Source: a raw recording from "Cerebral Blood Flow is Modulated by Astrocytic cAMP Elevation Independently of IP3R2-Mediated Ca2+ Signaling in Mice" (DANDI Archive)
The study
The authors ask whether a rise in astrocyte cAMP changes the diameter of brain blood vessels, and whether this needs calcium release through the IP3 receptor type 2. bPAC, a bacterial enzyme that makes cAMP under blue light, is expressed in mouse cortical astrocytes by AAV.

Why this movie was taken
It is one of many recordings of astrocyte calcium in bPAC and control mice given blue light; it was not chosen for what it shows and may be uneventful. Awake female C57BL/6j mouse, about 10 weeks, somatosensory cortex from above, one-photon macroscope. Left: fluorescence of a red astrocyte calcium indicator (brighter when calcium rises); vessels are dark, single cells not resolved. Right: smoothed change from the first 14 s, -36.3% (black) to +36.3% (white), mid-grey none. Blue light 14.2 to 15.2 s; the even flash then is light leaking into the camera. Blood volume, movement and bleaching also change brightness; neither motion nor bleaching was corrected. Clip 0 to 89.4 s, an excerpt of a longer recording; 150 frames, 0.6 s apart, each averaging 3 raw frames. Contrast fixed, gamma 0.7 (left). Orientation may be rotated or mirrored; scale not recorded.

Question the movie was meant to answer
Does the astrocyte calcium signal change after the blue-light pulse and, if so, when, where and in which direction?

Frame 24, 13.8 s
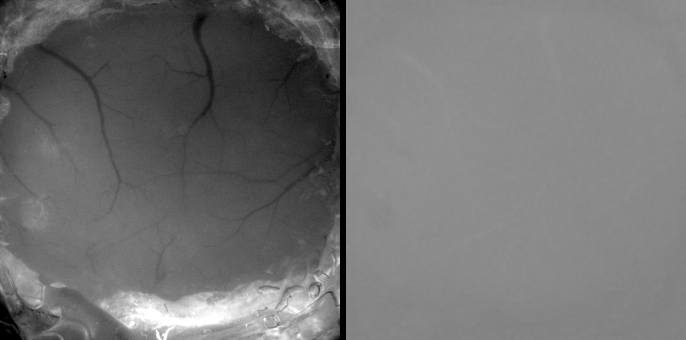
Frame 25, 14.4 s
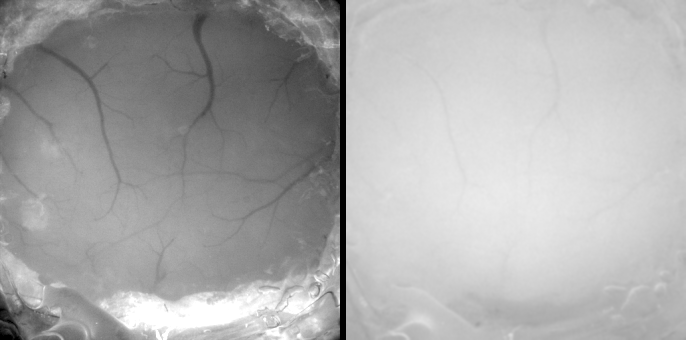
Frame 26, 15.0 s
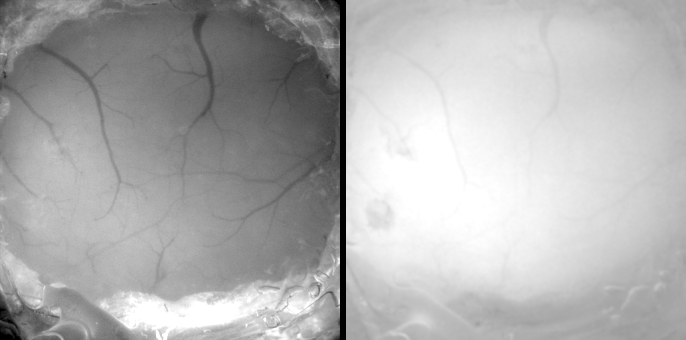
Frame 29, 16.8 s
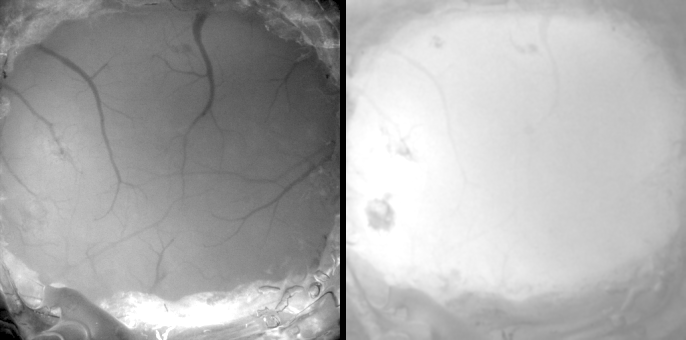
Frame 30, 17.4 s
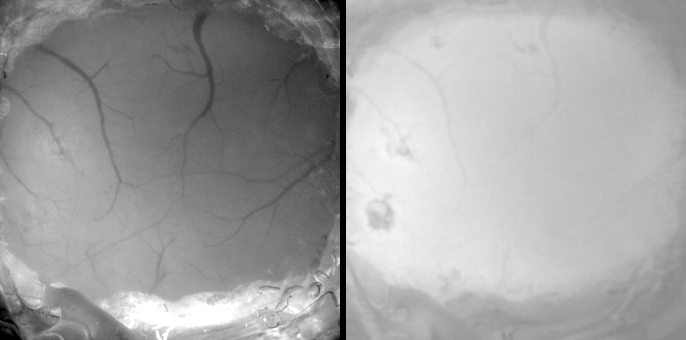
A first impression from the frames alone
The brightest region moves from mid/lower cortex during the flash to the stronger flank after it, so the response does not follow the flash profile. Seen: in the first lit frame (14.4 s) the change map is brightest toward mid and lower cortex, and the later-stronger flank is slightly greyer. By 15.0-16.8 s the gradient has reversed, with the flank at or over the map ceiling. Inference: if the 14.4 s map roughly reflects delivered blue light, the flank received no extra light. Its larger lasting rise then points to local bPAC level, indicator level or astrocyte state, which weakens the light-dose explanation in the summary. Caveat: the flank has brighter resting fluorescence, so an additive leak divided by it would look smaller there.

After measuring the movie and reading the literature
Bright-spot shift: stray flash light, then calcium response
The brightest patch of mouse cortex seems to move just after a blue flash, but in this mouse that is mainly stray flash light giving way to the calcium-indicator signal, which is largest where the cortex was already bright; why it is largest there is not settled.

First, what could not be tested: bPAC, indicator level and delivered blue light were not measured, so the reader's choice among local causes stays open. One test went partly against my reading, given below.

The brightest region does move. At frame 25 (14.4 s) the absolute rise is 1201 units in mid-lower cortex and 1142 on the flank; at frame 27 it is 1418 and 1708, far above noise. The peak moves left in 5 of 6 movies, 3 of 4 animals, the only control included; it does not in 16129999.

In this mouse the move is a change of signal. Across 3 of 3 recordings the flash map is nearly the same (r 0.97-0.99) while the later flank response differs about fourfold; the response makes up an estimated 4-6% of frame 25 there. In frame 26, whatever leak is subtracted, the flank already leads, so there is no sign that a response starts centrally and travels.

The reader inferred that the flank received no extra light. Relative to mid-lower cortex the flash agrees, by about 5%; relative to right cortex it does not (1142 vs 889). Nor is the leak a light meter: in the control it follows resting brightness at r 0.98. The flash pattern is a weak predictor of the response in this movie (R2 0.44), but light dose is not excluded.

Resting brightness is the most consistent predictor: r 0.88-0.95 at frame 32 in 5 of 5 bPAC recordings from three mice, 0.68-0.89 even as percentage change. That fits places where the indicator contributes more of the light. Fluctuations not evoked by the pulse share the response map strongly in 4 of 6 movies, control included, but not in the two other recordings of this same mouse (0.72 and 0.33 for the late window), and clipping is not the reason. In the main movie the response is also steeper than the fluctuations (flank ratio 1.19 against 1.06-1.10; 1.37 against 1.19 after bone subtraction). Indicator gain is therefore my leading account at about 60%, not a demonstrated one.

Processing matters. Averaging three raw frames mixes leak and response in frame 26, and the right panel is clipped in 19 of 176 main tiles at frame 29. Neither makes the shift, which is present in unclipped frames 25 and 27 of the left panel; the excerpt limits the unlit baseline to 14 s.

The nearest paper opened is PMC3586699, where blue pulses add background to red-indicator recordings. What remains is only its spatial form here. The source paper could not be found.

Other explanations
Local bPAC level or astrocyte state: about 20% as the main cause of the response map, more as a contributor. For: evoked steeper than fluctuations in main (2.09) and 16129999 (1.83), 1.0 in the one control; weak fluctuation match in the two other recordings of this mouse. Against: 16130046 exponent 1.09; resting brightness alone predicts the map in 5 of 5 bPAC recordings; the control has a left focus too.
Delivered light: about 10% as main cause, not excluded as contributor. For: flash is weaker at right and top (0.74, 0.62 of mid-lower); adding it helps in 16130054 (R2 0.57 to 0.74) and 16130046 (0.90 to 0.95). Against: no help in main (0.941 to 0.946), flash alone R2 0.44; partial r with F0 held is -0.20 to -0.58. But the leak is not a light meter: control leak follows F0 at r 0.98.
Baseline division: rejected. Clipping: rejected for main left panel; main right panel is clipped in 19 of 176 tiles at f29, and clipping makes the ring in 16130053.
Blue photoactivation of a red indicator: R-GECO1 half-life 0.56-0.94 s; signal outlasts this, but indicator identity and control expression are unknown, so a part is possible.
Blood volume, movement: could alter fluctuation maps and the late drift to 1.33; not separable.

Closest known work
Nearest: PMC3586699 (opened in passages): red calcium indicators with blue optogenetic light; the blue pulse adds brief background that was subtracted, and R-GECO1 photoactivates. Same: class of artefact. Differs: purified protein, cells and worms; no cortical maps. Left over here: only the spatial form of that background in one preparation.
PMC10487464 (opened in passages): red macroscope, thinned skull, blue LED, awake mice, Opto-alpha1AR astrocytes; plasma label, Gq not cAMP.
PMC8019746 (opened in passages): Optoalpha1AR astrocytes, two-photon RCaMP; no wide-field gradient in passages.
PMC4468581 (opened in passages): ChR2 astrocytes; blood-flow maps.
PMC6981284 (opened in passages): astrocyte calcium and cAMP; no bPAC map in passages.
PMC12440239 (opened): search words had no match.
PMC12554215 (abstract only): DdPAC in cortical astrocytes.
None seen reports this shift.

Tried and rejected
Withdrawn from my first version: (a) that clipping explains the weak fluctuation match in 16130054; the unclipped test gave the same. (b) The pre-pulse rise as strong evidence: its flank/mid-lower ratio is 1.10 at frame 23 and 1.19 at frame 24, frame 24 ends near pulse onset, and in other movies its match to the response is poor (-0.77 to 0.62). (c) Repeat in every movie; 16129999 fails.
Other tests: fluctuation match in the control falls to 0.78 (late) and 0.62 (early) at f32, and its early map has split-half r 0.21. Gain x flash product model is better than gain alone in 16130054 and 16130046, worse in main, 16129999 and control. Patch contrast could not bound the response share at f25. Bone subtraction leaves right cortex near zero in main (evoked 0.08), so it may over-correct. First script failed on an import.

